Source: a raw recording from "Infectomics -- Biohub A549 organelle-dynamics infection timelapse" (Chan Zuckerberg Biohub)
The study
The archive films live A549 human lung adenocarcinoma cells carrying fluorescent reporters, by combined label-free and light-sheet microscopy, with or without virus. With this marker it holds 45 dengue fields (MOI 5, five wells) and 9 uninfected control fields (well A1).

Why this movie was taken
It is one of the dengue fields, and was not chosen for what it shows. Left panel: fluorescence, green = G3BP1, a cytosolic protein that can gather in stress granules; magenta = pAL40, a viral infection reporter. The record does not give the reporter's design; from general knowledge, flavivirus sensors of this kind are anchored in the endoplasmic reticulum and move into the nucleus once cut by the viral protease. Right panel: label-free phase of the same field, one plane. There are 67 frames, 30 min apart, from 5 to 38 h after infection; 0.227 µm per pixel. Virus was added before filming. Fluorescence is a projection that may not span the whole cell depth, shown with gamma 0.7 and fixed contrast; the brightest parts can saturate. Bleaching, drift and focus are uncorrected. Fields of one well can overlap.

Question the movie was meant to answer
After exposure to dengue virus, do the distributions of G3BP1 and the infection reporter, and the cells' shape, change over time, and if so when and in which cells?

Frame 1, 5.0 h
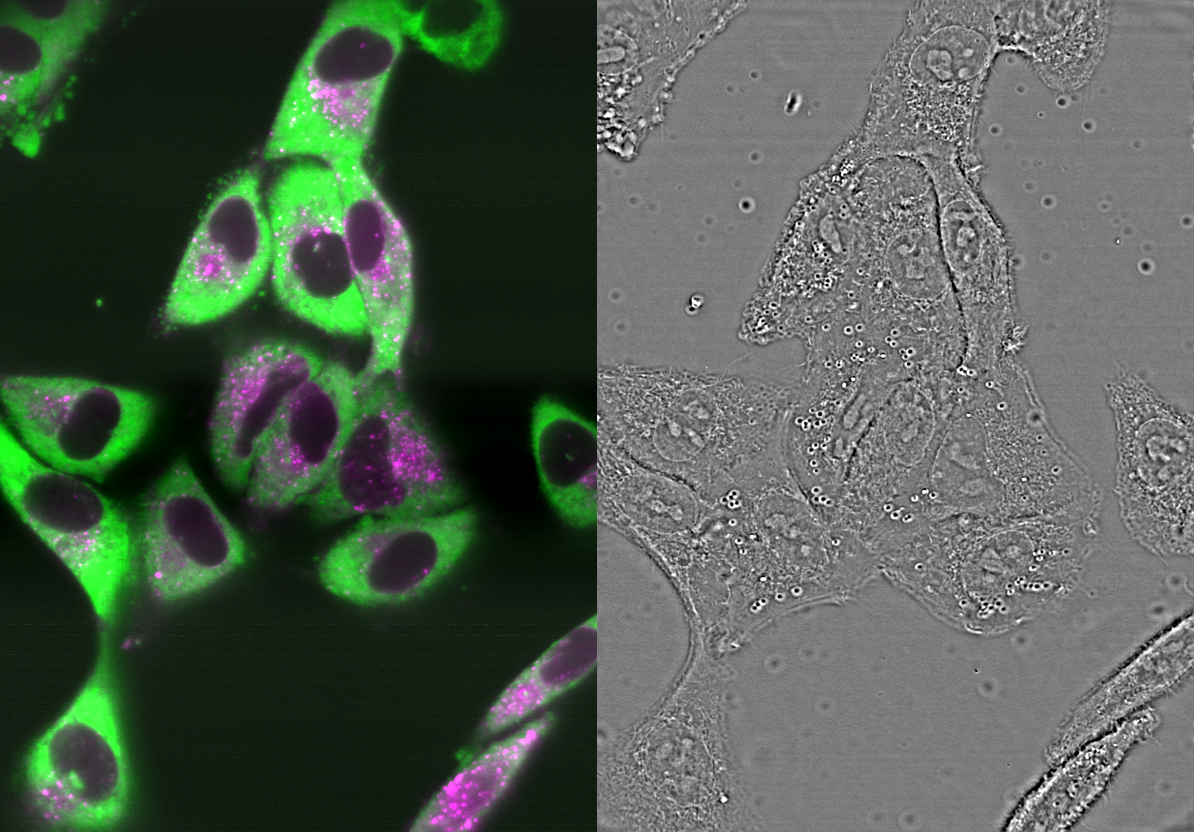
These A549 lung epithelial cells are about to show whether dengue virus can take over their cytoplasm and whether they mount a stress response. Dengue enters by endocytosis, and its RNA is translated at the endoplasmic reticulum into a polyprotein that is cut partly by the viral NS2B-NS3 protease; replication then proceeds on remodelled ER membranes. G3BP1 is an RNA-binding protein that condenses with stalled mRNAs into stress granules when translation initiation is blocked, although in other work dengue-infected cells made no granules and resisted arsenite-induced ones [PMC5225315]. A published sensor of this kind is held in the ER and enters the nucleus once the viral protease cuts it [PMC9640912]; pAL40 probably works the same way.

At 5 h neither response is evident. G3BP1 fills the cytoplasm smoothly and is largely excluded from nuclei, with no clear stress granules, and its level differs between cells, probably through unequal expression. pAL40 shows a dim cytoplasmic network with a nuclear rim, as an uncut ER-anchored protein should, plus brighter puncta beside the nucleus, perhaps Golgi, endosomes or lysosomes. Nuclei hold only about 0.7 times the cytoplasmic signal, as in uninfected fields. The cells are spread and in contact, with intact nuclei and distinct nucleoli in phase. Virus may already be inside, but this frame cannot tell which cells are infected.

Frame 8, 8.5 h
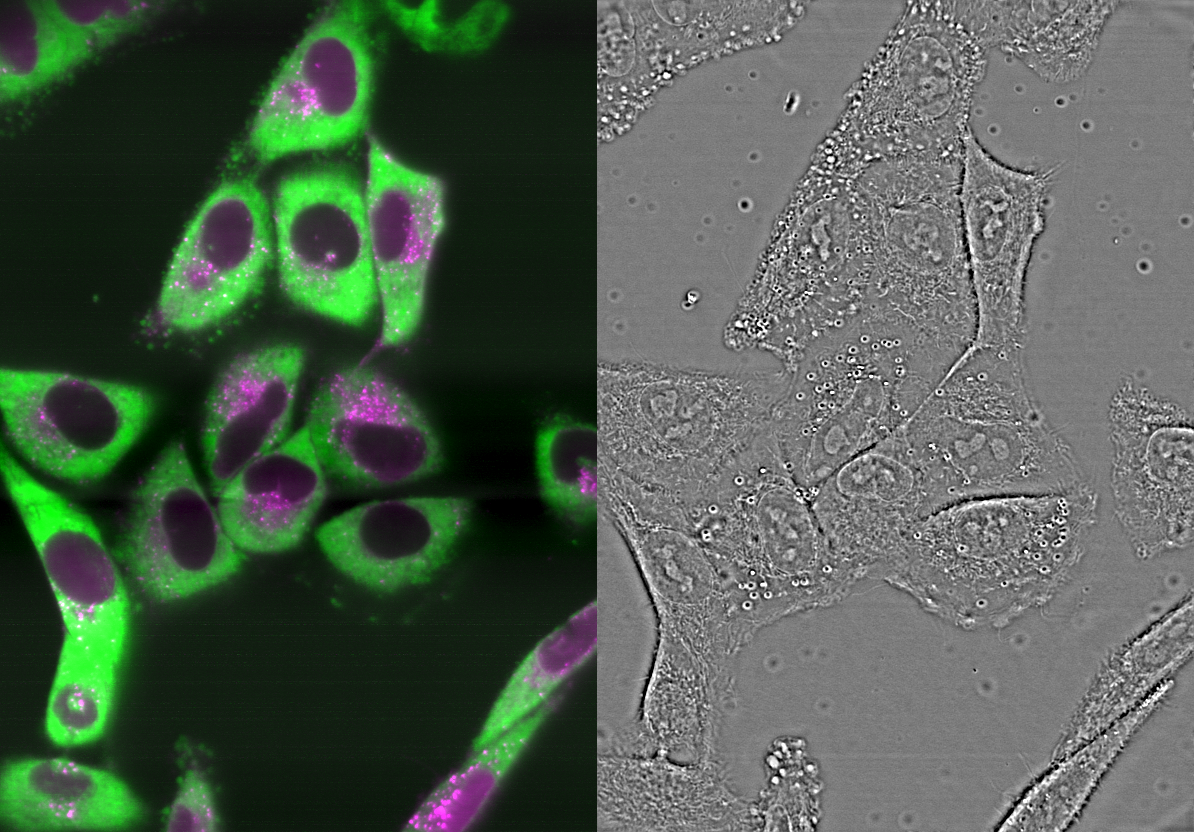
The cells are still motile and cycling, and the first nuclei begin to gain pAL40. The slender cell beside the upper group draws its tail into a thin process while spreading a broader edge outward. A central cell slips past its neighbour and its nucleus reorients. At the lower left the teardrop cell divides: by 8 h its nuclear boundary is gone and G3BP1 floods the nuclear area around a mottled centre, probably chromosomes, and by 8.5 h two daughters face each other across a new boundary. The small, round nuclear profile is the re-forming nucleus of one of them.

G3BP1 stays smooth in the cell bodies. Small G3BP1-filled dots outside the upper cells accompany phase-visible bumps along thin edges, so they are probably blebs or membrane protrusions rather than stress granules.

pAL40 puncta stay clustered beside nuclei. In one central cell they largely clear from over the nucleus, supporting an earlier position above or below it. In the uppermost cell the nuclear signal climbs from about 0.8 to 1.5 times the cytoplasm, and a cell at the upper-left corner reaches about twice; most other nuclei remain below their cytoplasm. This is an early hint of cleavage, close to the 8 h onset reported for a similar sensor [PMC9640912].

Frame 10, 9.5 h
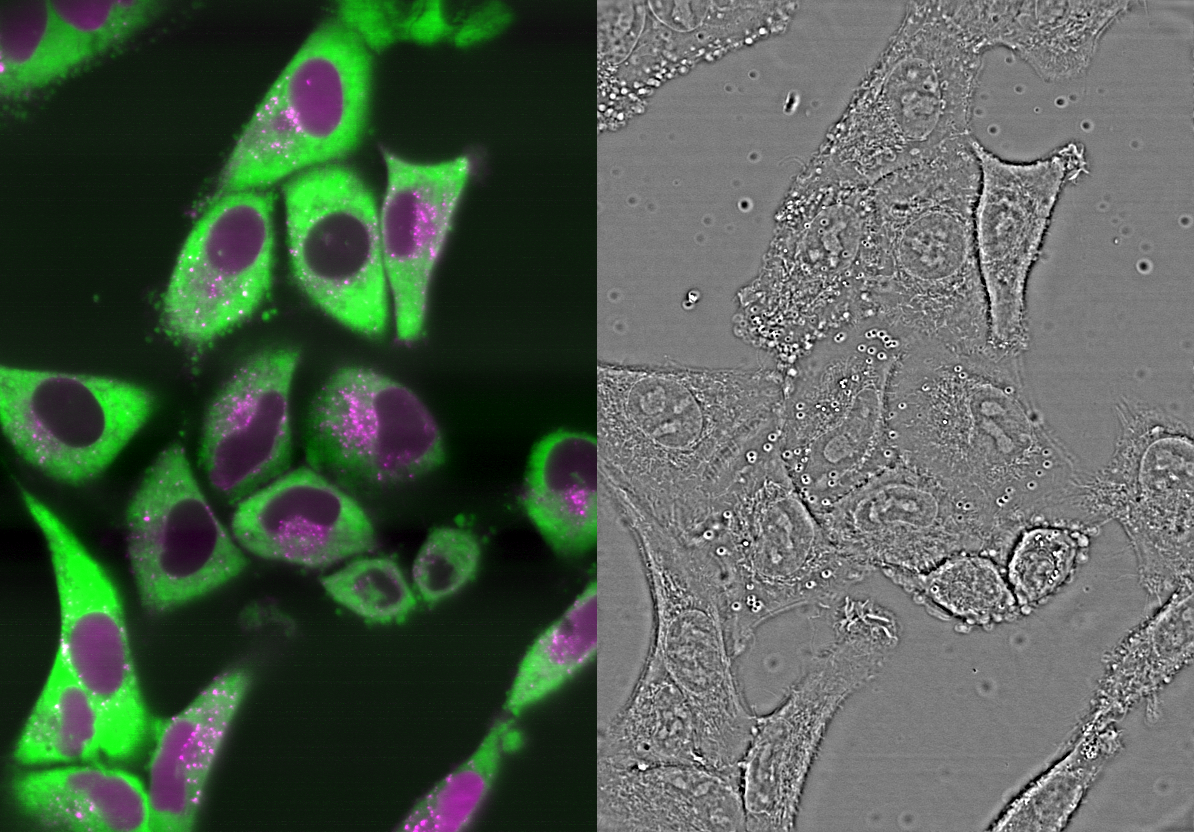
One cell in the lower central group divides, so the culture is still cycling. It is spread at 8.5 h, then rounds on retraction fibres by 9 h. G3BP1 floods the cell except for a central dark zone, probably condensed chromosomes after nuclear envelope breakdown, and pAL40 puncta sit toward the periphery. By 9.5 h two small daughters lie side by side with blebbing edges and G3BP1-poor, partly ring-like areas, probably re-forming nuclei. G3BP1 stays smooth, so this rounding is mitosis rather than a stress-granule response or death.

Elsewhere, the slender cell withdraws its tail by 9.5 h as its opposite edge ruffles, and a cell from below pushes a ruffling front into the gap. At the lower left the teardrop cell's daughters respread, and the small round nucleus becomes larger and elongated.

pAL40 begins to change compartment. By 9.5 h about a third of measurable nuclei hold more than twice the cytoplasmic signal, against one of sixteen at 8.5 h. In the uppermost cell, which has not divided, nuclear pAL40 rises as cytoplasmic pAL40 falls, as release from the ER would produce. Uninfected fields show no such shift, so viral protease activity is the likely cause. Many central nuclei stay dim.

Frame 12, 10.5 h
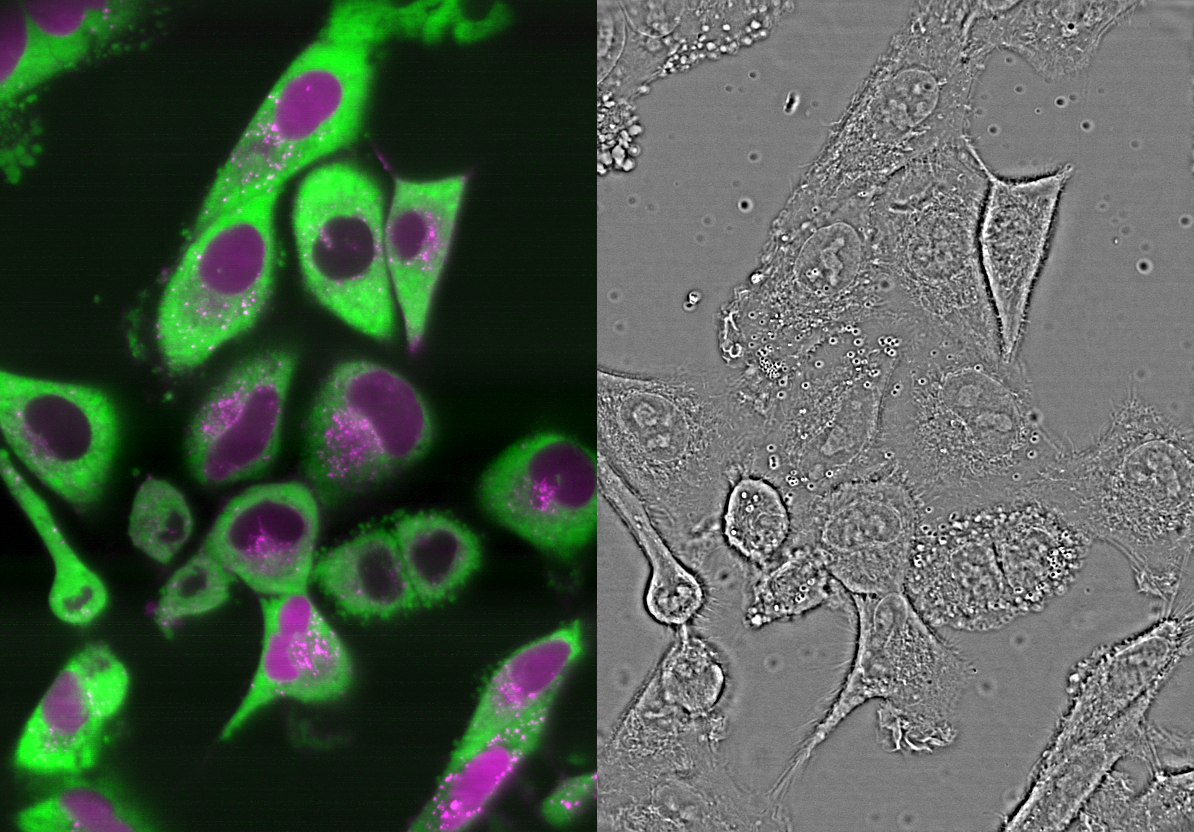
Two more cells divide, so exposure to virus has not stopped the cycle in this field. The central cell beside the lower group rounds by 10 h, when G3BP1 floods its former nuclear area and pAL40 gathers into a few bright peripheral puncta; by 10.5 h it is two small daughters. The tailed cell above the teardrop's daughters loses its nuclear boundary by 10 h while still elongated. At 10.5 h phase shows two rounded bodies joined by a narrow link, one keeping a long tail and the other overlying a teardrop daughter.

The tailed cell's nuclear pAL40 disperses as the envelope opens, so low nuclear signal in newborn cells may reflect mitotic reset rather than absence of cleavage.

The lower central daughters respread, with rounder G3BP1-poor nuclei and blebbing edges. The cell from below pulls into the gap, trailing a tail; its bright nucleus becomes lobed, perhaps from squeezing.

No stress granules appear, but pAL40 keeps moving inward: 9 of 15 measured nuclei now exceed twice their cytoplasm. In the uppermost cell the ratio reaches about 6, and the upper central elongated nucleus is about 3.5 times its cytoplasm, both without division, which fits spreading protease activity.

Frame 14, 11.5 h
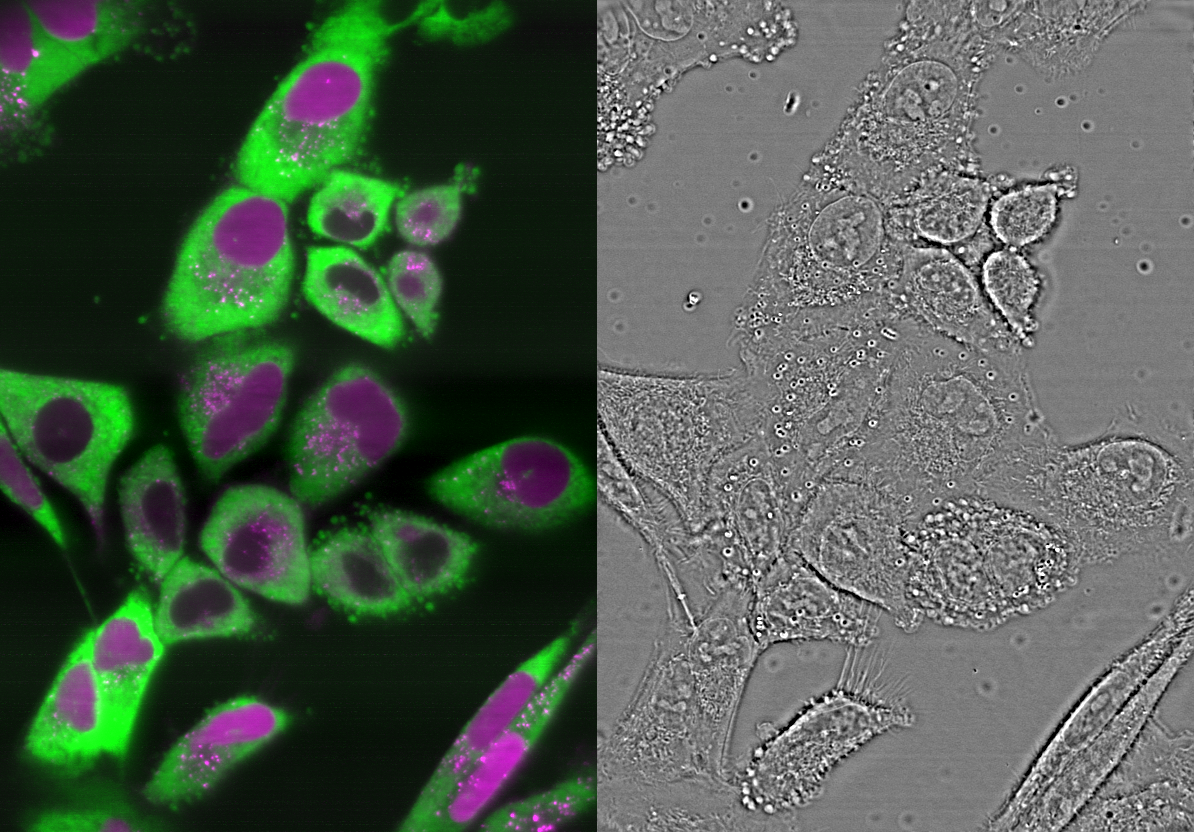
Two more upper cells divide almost in step, the oval cell and its slender neighbour. Both are spread at 10.5 h and round by 11 h, when a G3BP1-poor bar in the oval cell probably marks aligned chromosomes. By 11.5 h each has become two small daughters with re-forming nuclei.

The tailed lower-left cell's daughters show how quickly nuclear pAL40 can return: both nuclei are labelled again by 11 h, probably because a cleaved, nuclear-targeted pool is reimported once the envelope closes. The central cell's daughters spread but keep dim nuclei, so mitotic reset alone does not explain lasting dimness; probably little of their reporter has been cut yet. A fine G3BP1-containing thread still links the tailed cell's daughters.

The cell from below withdraws from the gap, leaving retraction fibres, and its lobed nucleus becomes elongated and smoother, supporting mechanical deformation. G3BP1 shows no stress granules.

Non-dividing cells continue to shift. In the large cell to the left of the oval cell, the nuclear-to-cytoplasmic pAL40 ratio climbs from about 0.9 at 8.5 h to 4 at 11.5 h, with the nuclear signal doubling while the cytoplasmic signal more than halves. That exchange fits release from the ER better than a general rise in expression.

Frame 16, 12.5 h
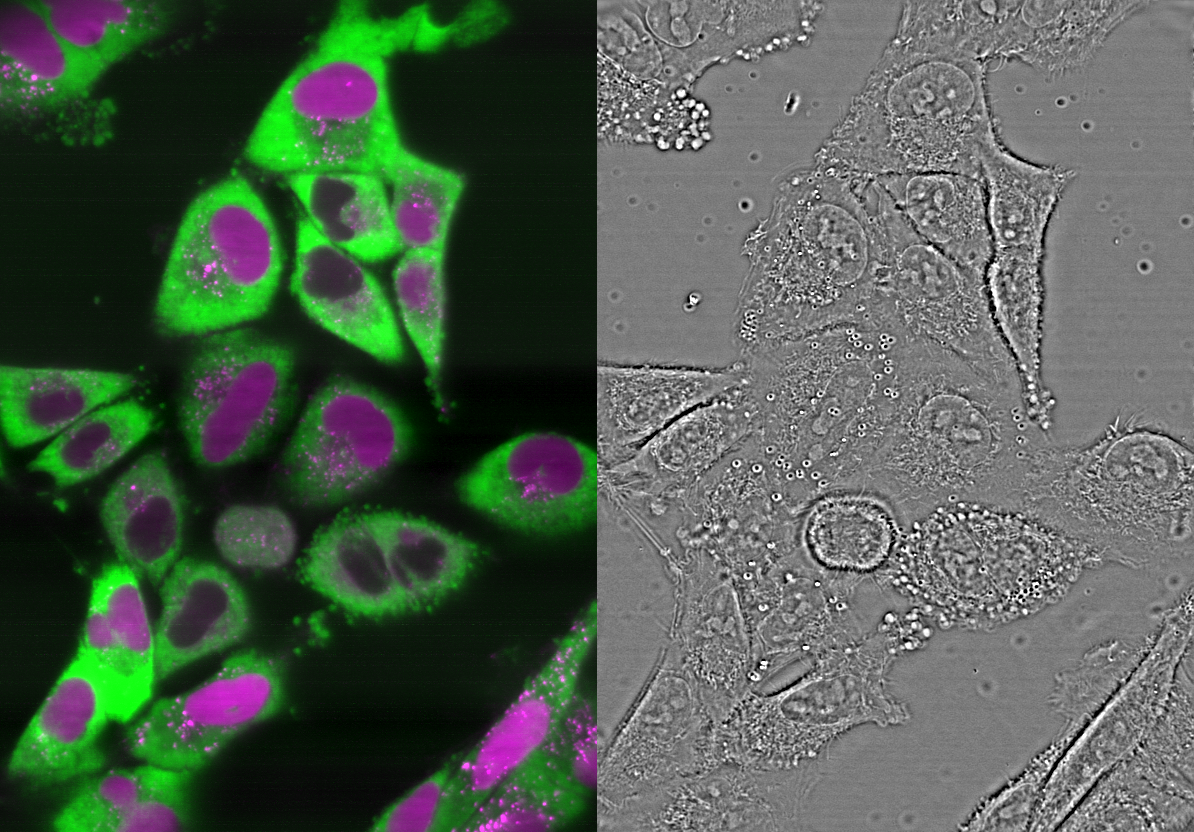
Division continues while most cells come to carry pAL40 in the nucleus. The left-edge cell, spread at 11.5 h, is round on retraction fibres by 12 h. Its envelope has evidently broken down, since G3BP1 floods the former nuclear space around a mottled dark centre that is probably chromosomes. By 12.5 h two daughters are already spreading, with nuclear pAL40 about twice the cytoplasm, compared with slightly below it in their mother at 10.5 h. The upper slender cell's daughters have labelled nuclei again, whereas the oval cell's stay much dimmer, like their mother's, so dimness here probably marks cells whose reporter is largely uncut.

The central cell with crowded perinuclear puncta retracts its edges by 12 h and is a smooth sphere by 12.5 h, its puncta dispersed and nuclear boundary lost. Mitotic entry fits better than death; its weak G3BP1 may only mean the sphere rises out of the imaged depth.

The cell from below spreads again against the lower group, so its withdrawal was reversible. G3BP1 forms no clear stress granules. Fourteen of 18 measured nuclei now exceed twice their cytoplasm, and the uppermost cell reaches about twelvefold; uninfected fields stay near one, so infection has probably reached most of this field.

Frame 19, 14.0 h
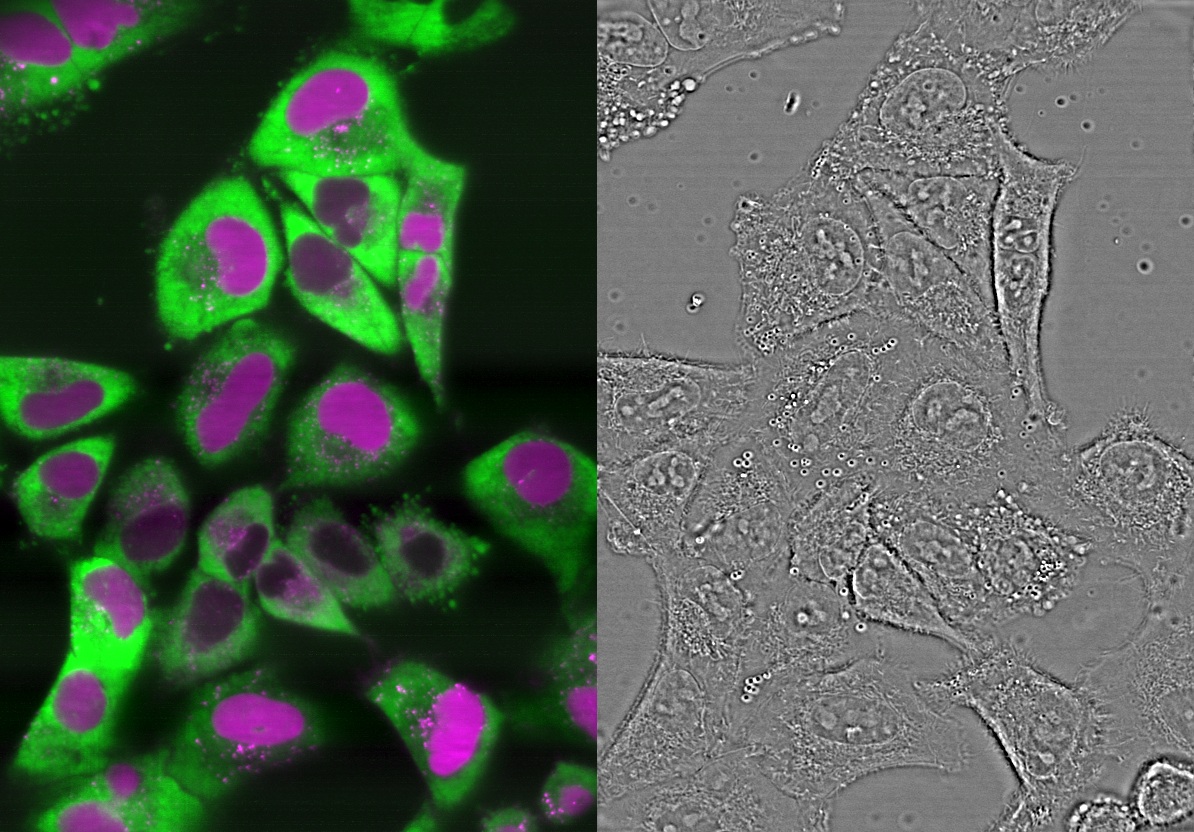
The smooth sphere proves to be mitotic: by 13 h it is two small daughters, and by 14 h they have flattened and one extends a tail. Their G3BP1 signal strengthens as they spread, consistent with the sphere having risen out of the imaged depth. pAL40 puncta regroup beside indented, dim nuclei, as a Golgi or endosomal cluster would around the re-formed centrosomal region. At the lower right margin another cell is a sphere at 13.5 h and a pair by 14 h, so division continues.

Nuclear pAL40 keeps rising after division: in one left-edge daughter the nuclear-to-cytoplasmic ratio goes from about 2 to 7 between 12.5 and 14 h, too slowly for reimport alone and more like continuing cleavage. The oval cell's daughters lag at just under two.

The elongated lower-right cell retracts between 13 and 13.5 h, becoming a compact polygon that spreads into the gap. A central non-dividing nucleus nearly doubles its pAL40 while its cytoplasm stays low; its puncta persist, so puncta and cleaved nuclear protein are probably separate pools. G3BP1 remains free of clear stress granules.

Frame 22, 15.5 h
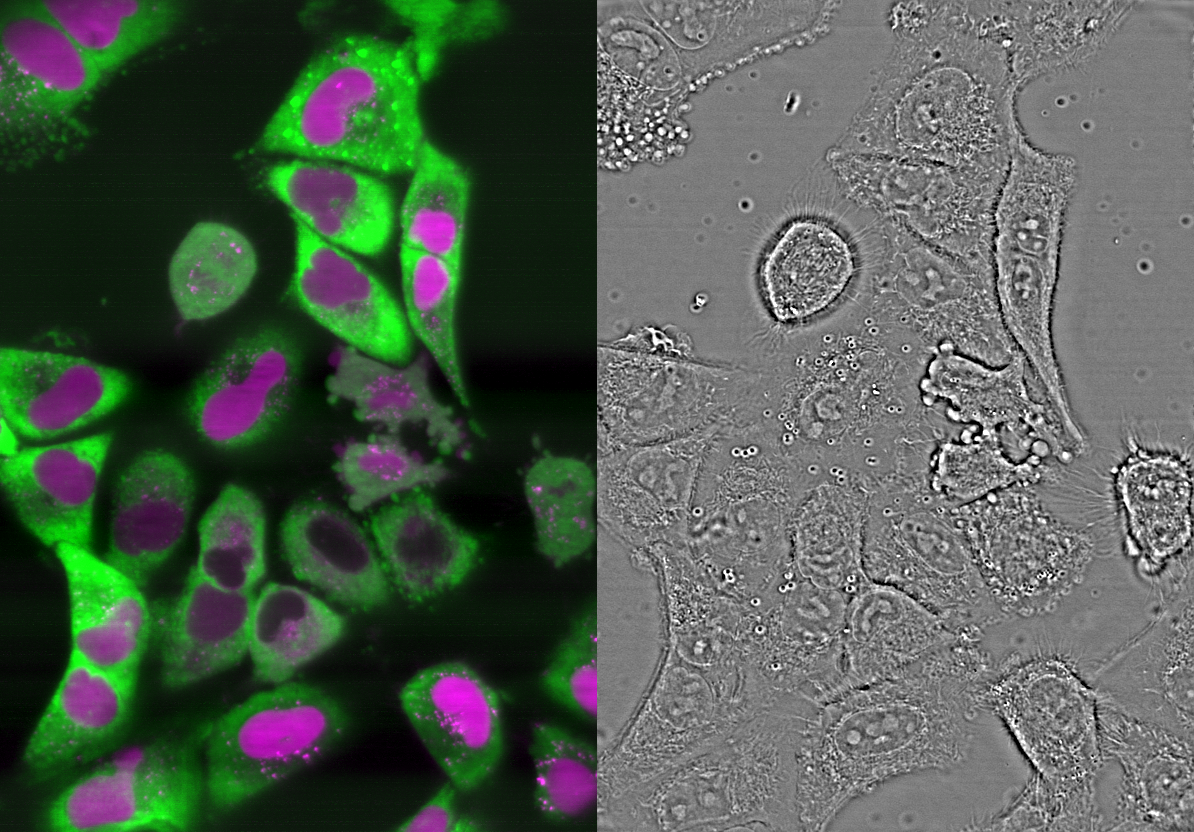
Three more cells enter mitosis, so the cycle continues ten hours into filming even in cells whose reporter is already nuclear. The central cell with the bright round nucleus loses its nuclear boundary and rounds by 15 h; by 15.5 h it is two daughters with vigorously blebbing edges, probably cortical contractility during cytokinesis. The large upper-left cell rounds on retraction fibres by 15.5 h, and the right-edge cell, its nuclear pAL40 already dispersed at 15 h, rounds further. In all three the soluble nuclear pool disperses while pAL40 puncta survive, supporting separate nuclear and vesicle-like pools. Infection, if cleavage reports it, therefore did not arrest these cells.

The central elongated nucleus narrows into a dumbbell yet still excludes G3BP1, so this is interphase deformation, not division.

In the uppermost cell, round G3BP1-bright spots appear at 15.5 h. They are scattered through the cytoplasm, some beside the nucleus, and phase shows no matching blebs, so they are the first good stress-granule candidates.

The oval cell's daughters now convert too, their nuclear pAL40 reaching about five to six times the cytoplasm. The lower central daughters and the sphere's daughters still keep dim nuclei.

